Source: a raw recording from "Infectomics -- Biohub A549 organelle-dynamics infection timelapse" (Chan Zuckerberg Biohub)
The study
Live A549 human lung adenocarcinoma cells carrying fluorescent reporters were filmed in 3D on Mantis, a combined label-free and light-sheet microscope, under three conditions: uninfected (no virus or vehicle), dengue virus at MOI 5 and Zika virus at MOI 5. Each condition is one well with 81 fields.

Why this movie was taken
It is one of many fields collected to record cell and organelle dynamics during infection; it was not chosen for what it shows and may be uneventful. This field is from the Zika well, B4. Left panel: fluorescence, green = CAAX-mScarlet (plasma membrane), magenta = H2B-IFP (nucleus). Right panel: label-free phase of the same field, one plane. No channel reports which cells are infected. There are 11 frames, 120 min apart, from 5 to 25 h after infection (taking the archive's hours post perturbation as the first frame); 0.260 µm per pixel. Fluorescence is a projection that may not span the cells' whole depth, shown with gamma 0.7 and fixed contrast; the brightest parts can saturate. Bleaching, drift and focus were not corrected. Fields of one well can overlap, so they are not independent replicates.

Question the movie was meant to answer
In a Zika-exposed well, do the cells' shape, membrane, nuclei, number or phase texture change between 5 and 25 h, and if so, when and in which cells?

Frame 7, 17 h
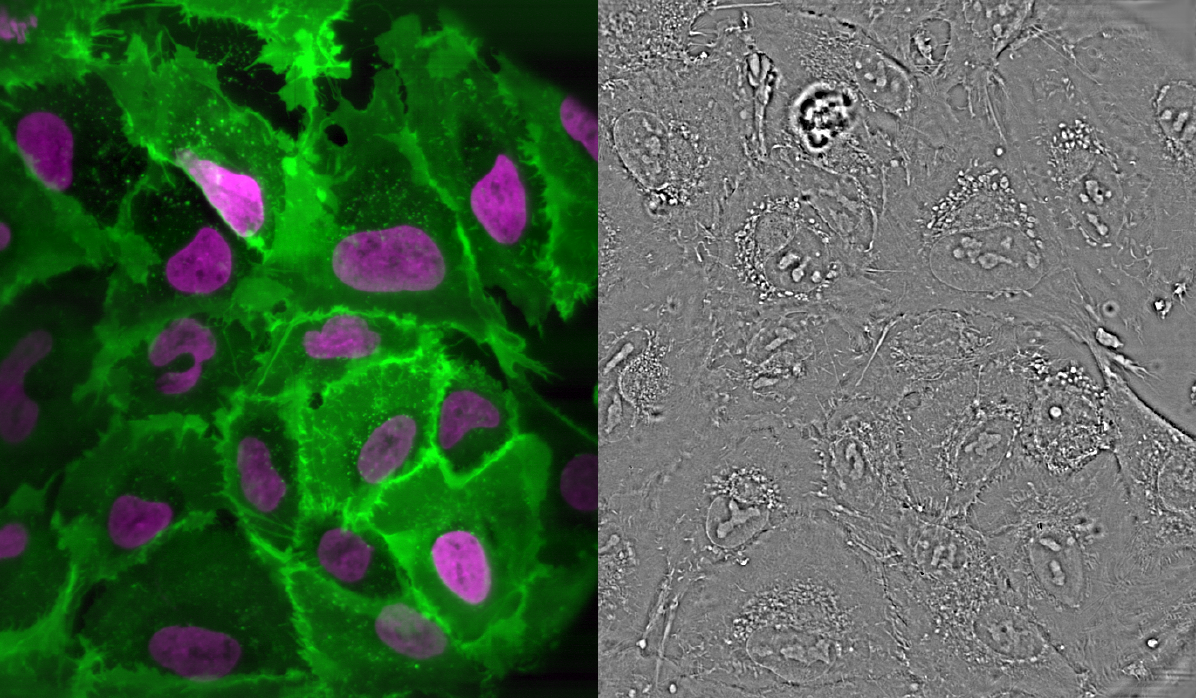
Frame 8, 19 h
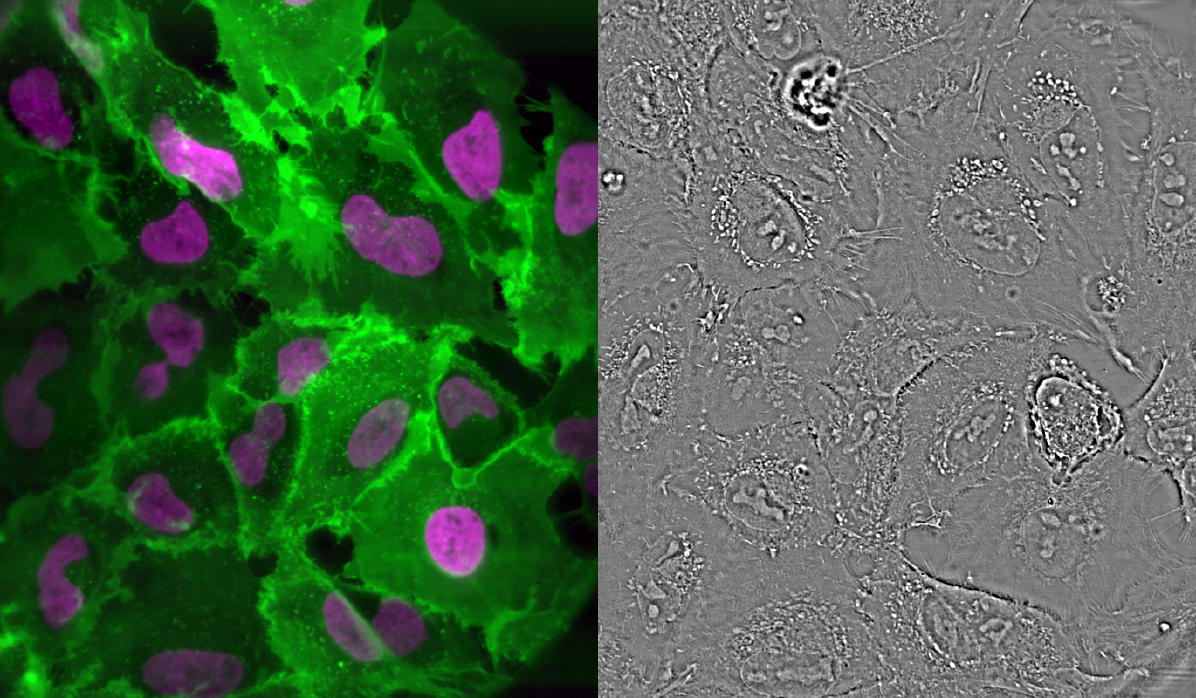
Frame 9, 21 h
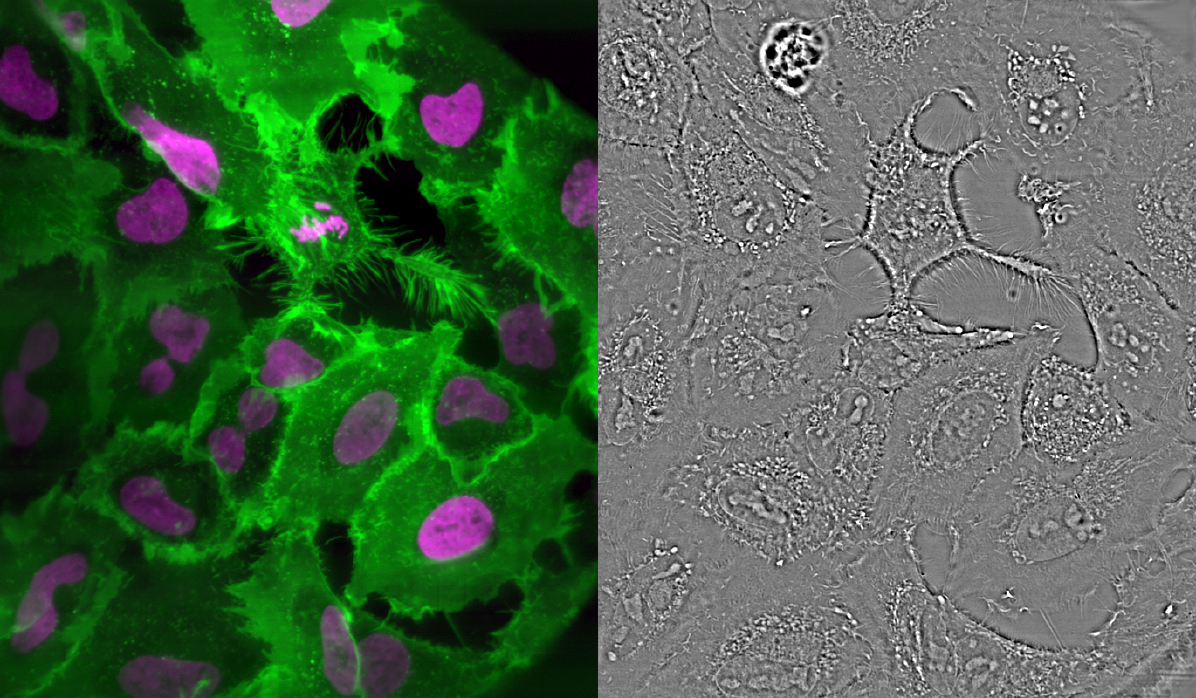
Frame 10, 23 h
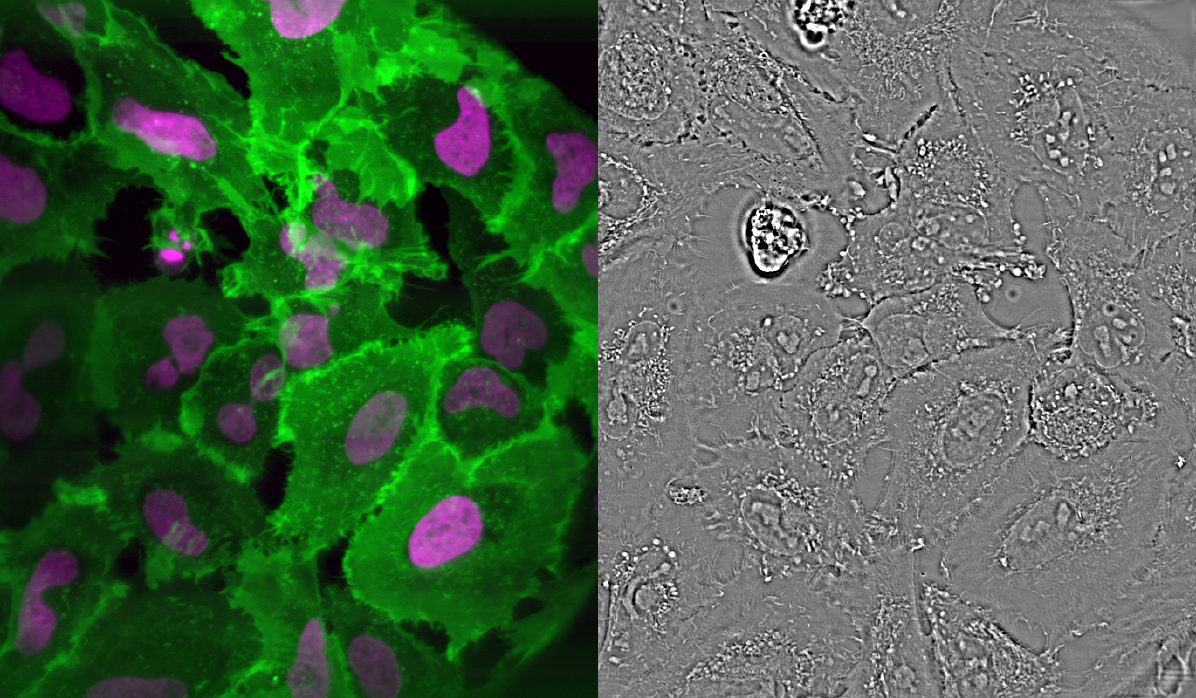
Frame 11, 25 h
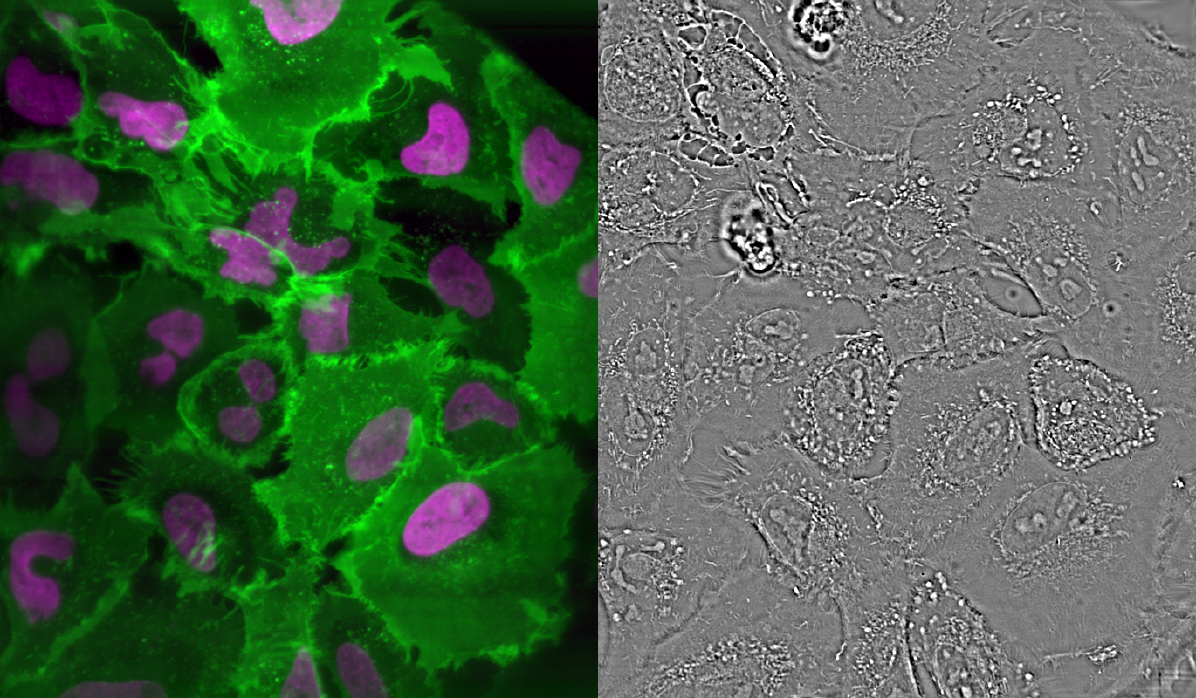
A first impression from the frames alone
A whole nucleus becomes progressively indented around a granular patch in a cell that is spread, not squeezed. Seen: the nucleus is nearly convex at 17-19 h, notched at 21 h and a deep bean at 23-25 h. Its H2B stays smooth, and coarse refractile granules collect beside it in phase. The cell remains flat and a gap borders it at 21 h, so crowding explains this case less well than it does the compact cell at right. Established: Zika gathers ER into a juxtanuclear viroplasm that indents nuclei, and centrosomal organelles can also do this. Inference: this is the field's best-timed candidate for indentation by something growing inside the cell, beginning between 19 and 21 h. Infection is not measured, so a viroplasm is only one option.

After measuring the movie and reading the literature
A nucleus caves in beside a granular patch
In one flat cell from a Zika-exposed well, a smooth nucleus caves in beside a patch of textured cytoplasm that was already there hours earlier; this resembles a known sign of Zika infection, but no marker shows that this cell is infected and one uninfected cell also made such a nucleus.

First, what cannot be tested: no channel marks virus, ER, Golgi or centrosome, and the 3D stack is not available. The cause of the notch is therefore inferred.

The observation concerns one cell. Its nucleus, tracked for six frames, is nearly convex at 15-19 h (solidity 0.96-0.97), notched at 21 h (0.93) and bean-shaped at 23-25 h (about 0.90); the notch deepens from about 1 to 3 um. Thresholding, saturation and a neighbour's edge do not explain it. Projection is an unlikely source, because the one-plane phase outline follows the same contour, but the height of the patch is unknown.

Two parts of the first account need correction. The patch does not appear with the notch: a finely textured region with a coarse granule cap is already on that side at 15 h, and texture there stays flat afterwards while the opposite side rises. And the change is a step between 19 and 21 h, then a plateau, in an interval when the nucleus also moved about 12 um, lost 22% of its projected area and had a rounded neighbour. A mechanical trigger is possible.

Does it track the Zika well? With movie labels hidden I scored clear beans at 25 h in 9 of 45 objects from three Zika fields, 1 of 36 from two uninfected fields and 0 of 13 from one dengue field. One-sided texture was also commoner in Zika at 25 h (16/45 against 1/36). Several results go the other way. At 5 h one-sided texture was found in 9/20 uninfected and 9/29 Zika nuclei, so the patch alone is not specific. The uninfected bean is genuine, probably soon after division. Texture and notch coincide in only 9/18 low-solidity Zika objects at 25 h and 8/19 at 21 h. Median texture does not separate conditions. Dengue had three lobed nuclei. With one well per condition and possible overlap, this is an association in the fields counted, not a demonstrated viral effect.

The best explanation, about 60%, is a juxtanuclear Zika replication compartment. The nearest paper, PMC8699624, reports that the viroplasm is mature in 79% of infected cells at 24 h beside a typically bean-like nucleus. PMC13288479 shows one-sided Zika vesicles in A549 cells, and PMC10754076 dates compartments from 16 h. Rivals are an ordinary Golgi-centrosome centre and a purely mechanical fold. The archive has no paper. What remains new is only the order of events in one unmarked cell. Staining for dsRNA, ER, Golgi and pericentrin, with the stack, would decide.

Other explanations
1. Ordinary Golgi-centrosome centre with lysosomes or lipid droplets indenting the nucleus, without virus: about 20%. For: one-sided texture in uninfected cells at 5 h (9/20) and 1/36 uninfected beans. The likely mitotic neighbour had a similar granule collar and a 3.1 um notch at 19 h. Against: beans and one-sidedness are rarer in uninfected fields at 25 h.
2. Mechanical step alone (nuclear movement, retraction or the neighbour rounding): about 15%. For: same 2 h interval, area down 22%. Against: area recovers to 238-244 um2 while the notch stays. It may be the trigger with the patch fixing the place; untested.
3. Post-mitotic reshaping, as in the uninfected bean: under 3% for this cell, which does not divide between 15 and 25 h in the frames available (2 h sampling).
4. Neighbour's edge: about 2%; none in the notch, though a lamella overlaps the nuclear tip at 23 h.
5. Projection, tilt or segmentation: about 2%; one-plane phase and H2B projection agree, but without the stack the patch could lie above or below the nucleus's edge.

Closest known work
Nearest: PMC8699624 (opened by passages): SNB19 astrocytoma cells; Zika viroplasm beside the nucleus, mature in 23% of infected cells at 12 h and 79% at 24 h; nucleus typically a concave 'bean-like' shape; dengue slower (48 h). Same shape, place and timing; differs in cell type and in having viral/ER stains. The text cites Fig. 1 and Movie S1 for this.
PMC13288479 (opened by passages): A549; Zika replication vesicles one-sided in about 80% of infected cells at 24 h, at the centrosome. Same cell line; nuclear indentation not found in passages read.
PMC10754076 (opened by passages): live HeLa ER imaging, compartments rise from 16 h; no notch found in passages read.
PMC11496782 (opened): label-free phase of JEV in live Vero, perinuclear convoluted membranes; no indentation in passages read.
PMC10766649 (opened by word search): SUN2 and flavivirus; no nuclear-shape statement found.
PMC13517270 (not opened): NS3 and replication compartment.
Left as new: only the single-cell, marker-free order (patch before notch; notch within one 2 h interval).

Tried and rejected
My first unblinded hand count (8/45 Zika, 0/36 uninfected) is withdrawn: label-hidden scoring gave 9/45 and 1/36. I had seen some of these nuclei in a check, so hiding was imperfect, and the denominators include merged nuclei. Solidity alone: rejected, since touching nuclei merge, in controls above all. Uncorrected solidity <0.91 at 25 h: Zika 7/15, 6/17, 3/13; uninfected 1/19, 3/17; dengue 3/13. With depth at least 2 um at 21-25 h, uninfected 001005 still gives 0.19 and dengue 0.23 against Zika 0.51, 0.41, 0.32. Median ring texture does not separate conditions at 25 h (Zika 29.2, uninfected 31.6, dengue 29.5). Tracking before 15 h: not used; the link at the field edge is uncertain, and an edge-cut concave nucleus at 9-11 h could be the same or another cell, so an earlier transient notch is not excluded. The third uninfected and two other Zika movies were not opened.

